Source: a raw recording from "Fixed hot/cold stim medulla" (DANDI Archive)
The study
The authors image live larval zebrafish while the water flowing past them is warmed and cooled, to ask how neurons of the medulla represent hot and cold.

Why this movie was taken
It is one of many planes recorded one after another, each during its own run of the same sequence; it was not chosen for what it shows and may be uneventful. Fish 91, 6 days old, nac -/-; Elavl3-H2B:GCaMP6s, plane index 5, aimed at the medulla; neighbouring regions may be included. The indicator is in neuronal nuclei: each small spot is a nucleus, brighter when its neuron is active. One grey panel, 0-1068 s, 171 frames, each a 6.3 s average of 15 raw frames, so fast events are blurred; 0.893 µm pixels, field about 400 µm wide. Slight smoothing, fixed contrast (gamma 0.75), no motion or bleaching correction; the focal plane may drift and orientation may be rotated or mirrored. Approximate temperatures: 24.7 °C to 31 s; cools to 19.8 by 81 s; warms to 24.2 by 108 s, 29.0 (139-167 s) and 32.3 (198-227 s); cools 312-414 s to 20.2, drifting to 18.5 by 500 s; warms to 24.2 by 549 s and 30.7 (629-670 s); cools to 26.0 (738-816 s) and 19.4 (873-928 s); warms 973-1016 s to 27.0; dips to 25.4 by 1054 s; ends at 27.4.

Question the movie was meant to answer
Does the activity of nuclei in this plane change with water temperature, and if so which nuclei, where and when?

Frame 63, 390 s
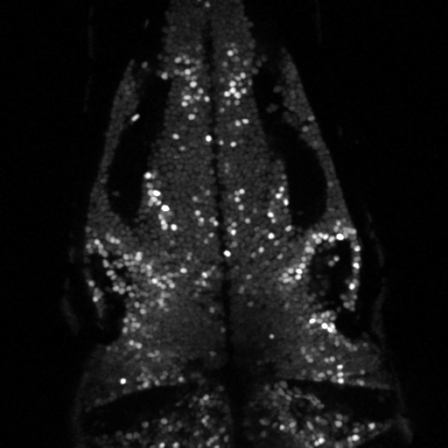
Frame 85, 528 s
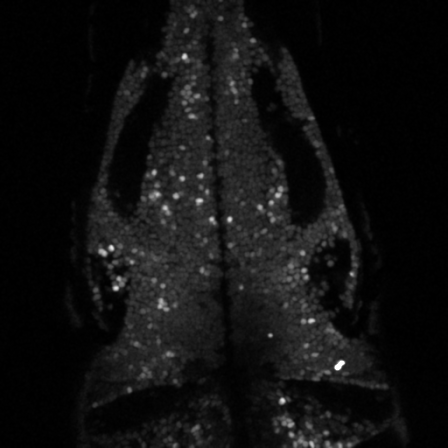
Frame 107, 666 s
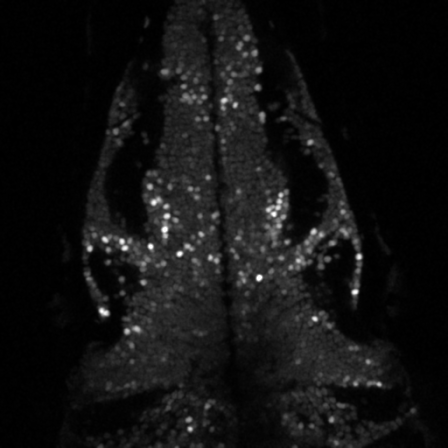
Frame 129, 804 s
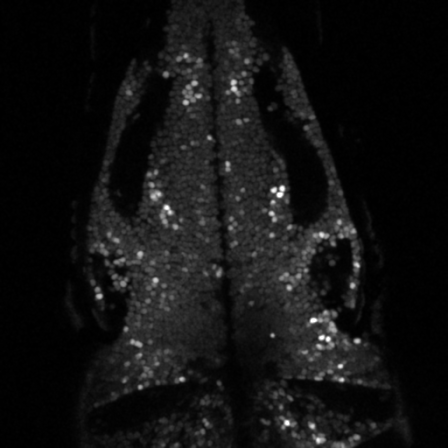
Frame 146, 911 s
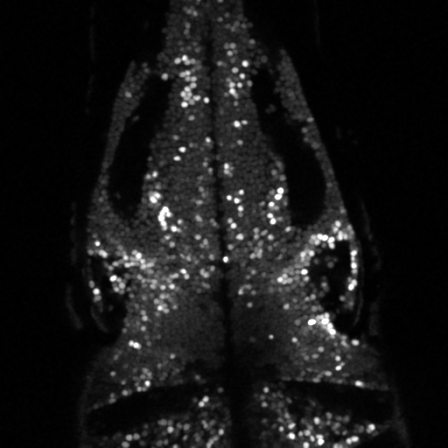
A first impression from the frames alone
Midline neurons mark cooling phases, one of them before the bilateral cold population. Frames: a midline nucleus absent at 302 s is bright at 333 s, about 20 s after cooling starts from 32 °C and while the pocket rims are still quiet; it stays bright to about 427 s. A midline nucleus placed somewhat more rostrally is bright at 760-792 s during the mild cooling, which barely engages the cold population. A nucleus placed like the first is bright again at 880-974 s during the third cooling. Inference: a few midline cells may report falling temperature at warm absolute values, earlier than the threshold-like cold population. Their position would suit a neuromodulatory or raphe-related identity, but that is a guess. The notes describe only the 748-804 s cell and do not link the episodes.

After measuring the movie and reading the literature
Midline neurons switch on inconsistently during cooling
In one fish, two nerve cells beside the hindbrain midline each lit up within seconds of one cooling of warm water, ahead of most cold-responding cells, but over four coolings one responded clearly in two and the other in one, so they are not dependable cooling sensors.

Three tests the proposal needs could not be run: repeats of the same ramp with the focal plane held, a swimming or flow-valve record, and a serotonergic marker. The repeat test that could be run came out against it. Nucleus A responds clearly in two of four coolings and C strongly in one, weakly in another; their strong responses fall in different coolings.

The episodes themselves are real. A goes from background to bright between 314 and 320 s, seconds into the cooling from 32 C, with water still near 31 C; the lateral cold nuclei reach half-height on average at 377 s, near 24.5 C. C goes on between 735 and 741 s as the mild cooling begins. What was read as one cell bright from 333 to 427 s is two neighbours, A then B, followed by D. The rims do join the mild cooling, later. A is not alone in being early: nine of 100 cold nuclei, A included, cross half-height by 320 s.

Depth is the main hazard, since focus drifts with temperature changes. With the cell masked, local texture in frames where A is dark matches its bright frames at up to 0.88 in cooling 1 and 0.80 in the mild cooling; C is dark at up to 0.85 and 0.90 in coolings 1 and 4. The failures therefore look genuine, but the match is not calibrated in micrometres, and A's two bright epochs match each other at only 0.72. C also fires from about 1020 s, after a warming. A is off at 459-515 s yet on at 930-980 s, both near 19 C.

The raw data were averaged over 6.3 s, smoothed and clipped to 8 bits. That blurs onsets by about one frame and can flatten peaks, and a single plane can lose a cell; it cannot by itself create episodes of 40 s or more. Fast firing and true onset order are lost.

Several results favour some link to cooling. A correlates with cooling rate at 0.46. Midline steps occur at all four coolings and at none of 26 sham times, though these cluster in four stretches. Two of eight onsets fall within 10 s of a cooling start, about 0.4 expected, marginal and post hoc. Of five other movies, only plane 1 of the same fish has such steps, with shams too; no matching plane was opened.

What is seen is four nuclei, one movie, inconsistent recruitment. The cause, whether ongoing bouts (my inference), adapting cooling signals or a response to switching or swimming, is untested. The nearest paper opened, PMC13376501, shows ongoing raphe activity without a thermal stimulus in the passages read; neither the source paper nor a report of such cells was found.

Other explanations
(1) Early cooling-rate cells with adaptation or history dependence, about 25%. For: onset latency, A's r=0.46 with cooling rate, steps at ramp starts and none at sham times. Against: failures in matched planes, C after a warming, A in slow drift and at steady 19 C. (2) Response to flow/valve switching, swimming or arousal at ramp start, about 17%. For: scattered other nuclei also step at 314-327 s. Against: long duration; not testable, no motor or flow trace. (3) Focal drift, about 8% for A and C. For: drift is large and temperature-related, and matching is uncalibrated. Against: matched dark frames, steps of one to two frames at a stable position. Not excluded for the fading of A and the appearance of B and D. (4) Raphe/serotonergic identity: position only, no marker; untested.

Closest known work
Nearest opened: PMC13376501 (passages): tph2 dorsal raphe neurons of juvenile zebrafish have substantial ongoing activity and respond to locomotion, vibration and light. Same: midline brainstem cells with ongoing activity. Differs: identified raphe, 3-week-old fish, no thermal stimulus in the passages read. Left as new: only the onset near 31 C of two unidentified cells, each in a different cooling. PMC8996001 (opened, passages): gradual cooling to about 11 C gives a mass calcium surge in pretectum and hindbrain; not single cells, far colder. PMC4751628 (abstract only): rostral raphe tph2 cells fire continuously in darkness; light, not temperature. PMC10942351 (abstract only): variable responses to identical visual stimuli in larval zebrafish.

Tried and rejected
Registration failed once on an unsupported argument, the first multi-movie run returned nothing, and one script stopped part-way after printing the values used; redone in checks. One-dimensional depth from texture was replaced by pairwise matching. Plane-wide step counts exceed shams (20-53) at coolings 1 and 4 (74, 62), when the cold population rises, but not at the warm-start coolings 2 and 3 (20, 36). Neither A nor C is among the top ten nuclei listed for rising in both warm-start coolings. Several cells in a check are duplicates of A and C.

